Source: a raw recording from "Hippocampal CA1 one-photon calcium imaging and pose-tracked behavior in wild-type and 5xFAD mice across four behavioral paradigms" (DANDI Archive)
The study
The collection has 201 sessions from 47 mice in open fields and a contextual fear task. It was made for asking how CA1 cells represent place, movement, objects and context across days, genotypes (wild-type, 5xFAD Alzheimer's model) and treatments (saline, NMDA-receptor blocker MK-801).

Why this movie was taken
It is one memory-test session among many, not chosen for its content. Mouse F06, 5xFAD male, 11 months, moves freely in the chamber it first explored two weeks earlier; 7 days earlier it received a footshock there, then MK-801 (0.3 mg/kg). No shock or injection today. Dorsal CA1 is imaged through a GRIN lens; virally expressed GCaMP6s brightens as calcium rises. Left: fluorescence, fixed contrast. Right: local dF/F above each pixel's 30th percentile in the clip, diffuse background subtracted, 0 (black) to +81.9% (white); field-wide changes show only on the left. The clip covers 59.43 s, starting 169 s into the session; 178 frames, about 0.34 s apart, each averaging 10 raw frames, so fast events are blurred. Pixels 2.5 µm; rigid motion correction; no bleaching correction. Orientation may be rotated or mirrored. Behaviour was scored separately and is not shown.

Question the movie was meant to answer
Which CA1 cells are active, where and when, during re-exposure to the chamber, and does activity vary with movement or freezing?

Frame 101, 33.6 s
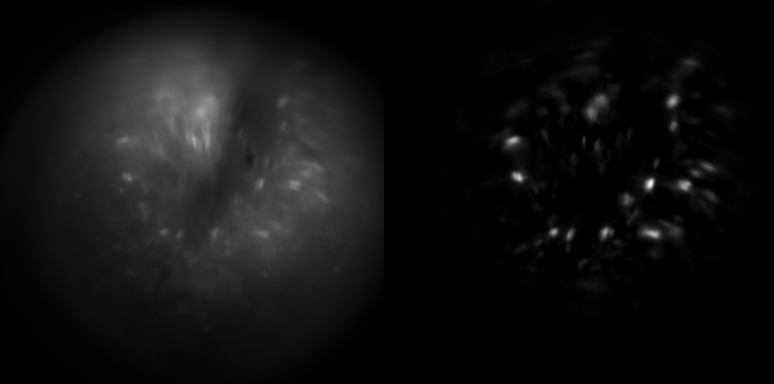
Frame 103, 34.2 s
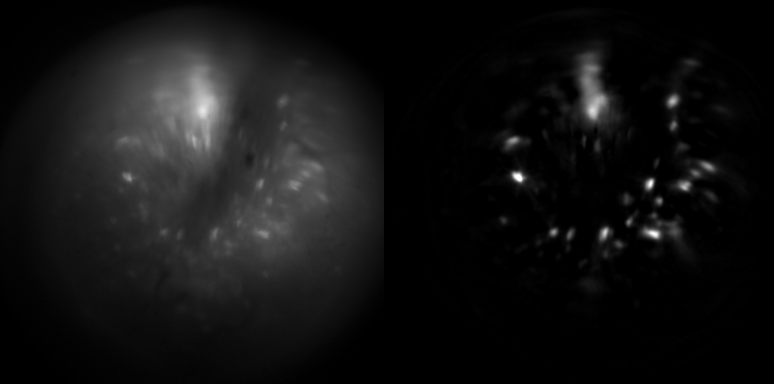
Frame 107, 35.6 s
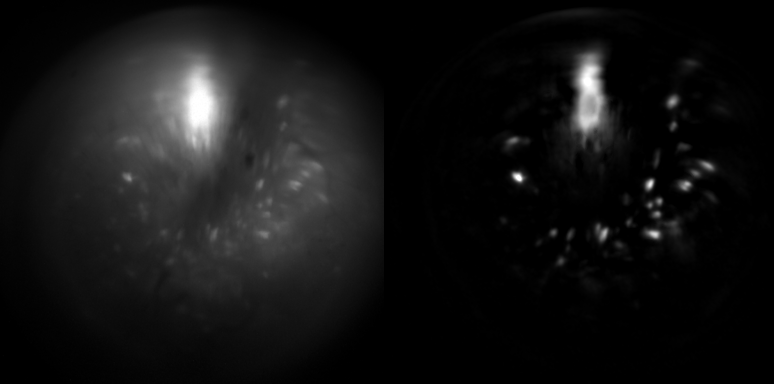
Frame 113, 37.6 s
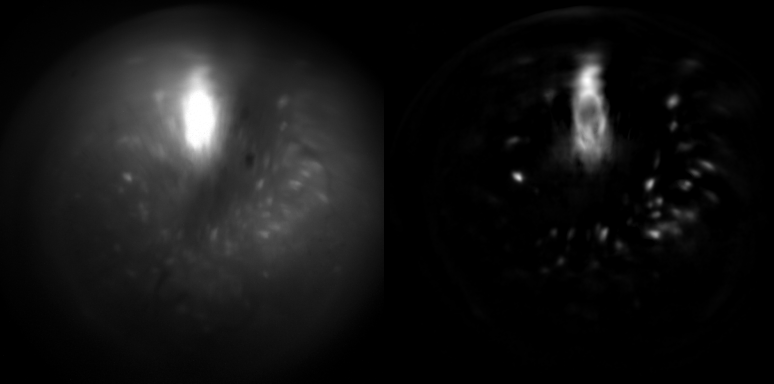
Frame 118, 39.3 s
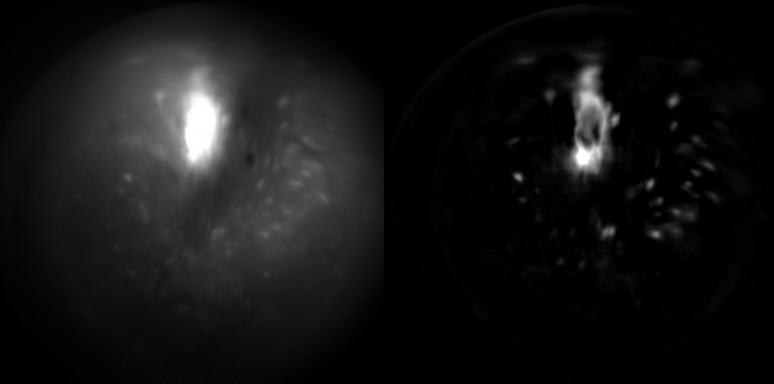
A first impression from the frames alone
Slow, confined calcium event that travels, stops and recovers from behind. Seen: a broad group of cells or processes beside the upper vessel brightens from 33.6 s. Its bright zone moves toward the field centre in steps until about 42 s while its upper part recovers, then it fades in place to faint streaks by 59.4 s. Notes give about 140 by 270 µm and roughly 30 µm/s. Known: slow confined calcium waves occur in CA1 after viral GCaMP expression [PMC11265795], and notes report one in a saline-treated wild-type mouse in this test. Inference: a virally induced wave is the leading reading. A focal seizure-like discharge, local depolarization or unusually strong firing are not excluded. It matters because this session is one of many used for memory analysis, and the event would contaminate traces and correlations.

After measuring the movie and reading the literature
Slow calcium wave in mouse hippocampus, probably virus-induced
In one mouse revisiting a chamber, a bright patch of raised calcium crept about a tenth of a millimetre through the hippocampus over ten seconds, stopped, and faded from behind; it resembles abnormal waves already blamed on virally delivered calcium sensors, but the cause was not tested here.

What is untested comes first. The virus as cause cannot be tested here: there is no titre series, transgenic control, field potential or histology. What follows is one event in one mouse, compared with five other one-minute movies.

A patch of CA1 beside a vessel lit up at 33-34 s and its bright zone then moved about 105-130 µm. The upper part faded while the lower part rose: 190 versus 80 grey levels at 35.6 s became 104 versus 240 at 43.3 s. The camera clipped in the core, so I repeated the timing on unsaturated pixels; they peaked in nearly the same order over 36-44 s. Registration and a fixed dark spot were stable. Scatter from a fixed source, drift, focus or frame averaging cannot produce this. The hollow centre in the right panel is inferred to be a clipping effect.

Front and rear moved at about 15-18 µm/s along a strip; whole-footprint fits give 22-46 µm/s and fit poorly. The reader's 30 µm/s is inside that range but not precise. The front stopped near 42.6 s and the patch faded in place to about its earlier level by 59 s. The last streaks were there before.

One detector run on all six movies finds travelling events at both thresholds in 2 of 6 movies and 2 of 5 mice. The second is a wild-type, saline-treated mouse with a larger wave at 22-26 µm/s, so 5xFAD and MK-801 are not required. The same F06 field two weeks earlier had a local event that hardly moved. Three other mice showed none comparable.

The best explanation is the calcium microwave described after high-titre AAV indicator expression: confined, plateau-like, 5-25 µm/s. The titre here is similar. Against it, the promoter is CAG, some speed estimates exceed the published range, and baseline brightness is not a consistent predictor: 95th percentile in F06, 79th in F32, and the mouse with the highest raw baseline had no wave. A seizure-like discharge is less likely but not excluded, since frames 0.34 s apart would hide fast rhythms; published hippocampal examples move much faster.

I first thought distant cells fell quiet during the wave. Controlling for motion and window position removes that.

No source paper was found and the record mentions no waves. What is left as new is narrow: a known kind of event, under another promoter and microscope, in 2 of 5 mice of a public dataset. Its value is practical: such sessions should be screened before traces and correlations are used.

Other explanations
1. Focal epileptiform discharge, about 16%. For: 5xFAD mice can be hyperexcitable; two pauses in the front. Against: a larger wave in a wild-type saline mouse; published slow hippocampal seizure sources move near 0.01 m/s; no rhythm seen, though 0.34 s frames hide anything above about 1.5 Hz. Missing test: LFP.
2. Spreading depolarization or other local depolarization, about 7%. For: slow travel. Against: published kainate wave crosses the whole field at ~1 cm/min and clears in 1-3 min; this one is confined and clears in seconds. Missing test: DC potential.
3. Unusually strong ordinary ensemble firing, about 6%. For: the same patch was active for 12 s at 13-25 s, but without travelling (displacement 18-28 µm). A lower-threshold component at 10.4-26.2 s shifts 171 µm but breaks up at the higher threshold, so scattered cells firing in turn can mimic displacement. Against: here the front is contiguous and survives both thresholds.
4. Optical or processing artefact, about 1%. Against: crossing traces, unsaturated peak order, stable registration.

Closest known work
Nearest: PMC11265795 (opened). Same: confined, slow, moving, plateau-like CA1 calcium waves after viral indicator expression, in wild-type and APP/PS1 mice, 5-25 µm/s, 200-300 µm. Differs: synapsin AAV and two-photon imaging; here CAG AAV-DJ, one-photon GRIN, freely moving 5xFAD and wild-type mice. What is left as new: 2 of 5 mice in this public dataset with such an event under a CAG vector. That paper already says other promoters cannot be excluded.
PMC4770289 (opened): CA1 microendoscopy after kainate; field-wide wave ~1 cm/min, 1-3 min recovery. Differs in speed, extent, trigger.
PMC5784157 (opened): slow moving calcium wave in 4-AP slices, ~0.01 m/s. Differs in speed and preparation.
PMC12405281 (opened): 5xFAD one-photon CA1 in fear conditioning, syn-GCaMP6f; no travelling calcium wave in passages returned.
PMC8775446 (opened): AAV-DJ-CAG-GCaMP6s in CA1; no wave in passages returned.
PMC10998915 (not opened, abstract): viral GCaMP6s in dentate gyrus causes seizures; different region and event.

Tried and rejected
Quieting of cells outside the wave: after regressing out motion and shifting the wave window in time, no distance group is unusual (F06 all 95 sources 14 of 29 shifts as low; >200 µm 6 of 29; F32 30-100 µm 6 of 29; F32 100-200 µm is higher, not lower). Dropped.
Stationary source with scatter: rejected. Motion or focus: rejected. Pauses as field-wide brightness changes: far-field difference r = -0.58, no positive coupling. Population burst as trigger: 36 rises in the onset bin in F06 but 0 in F32; dropped. Brightness as predictor: inconsistent across mice. Recurrence of a travelling wave in F06: the earlier session's event hardly moves, so only a local event recurs. Link to freezing: one event, not testable.

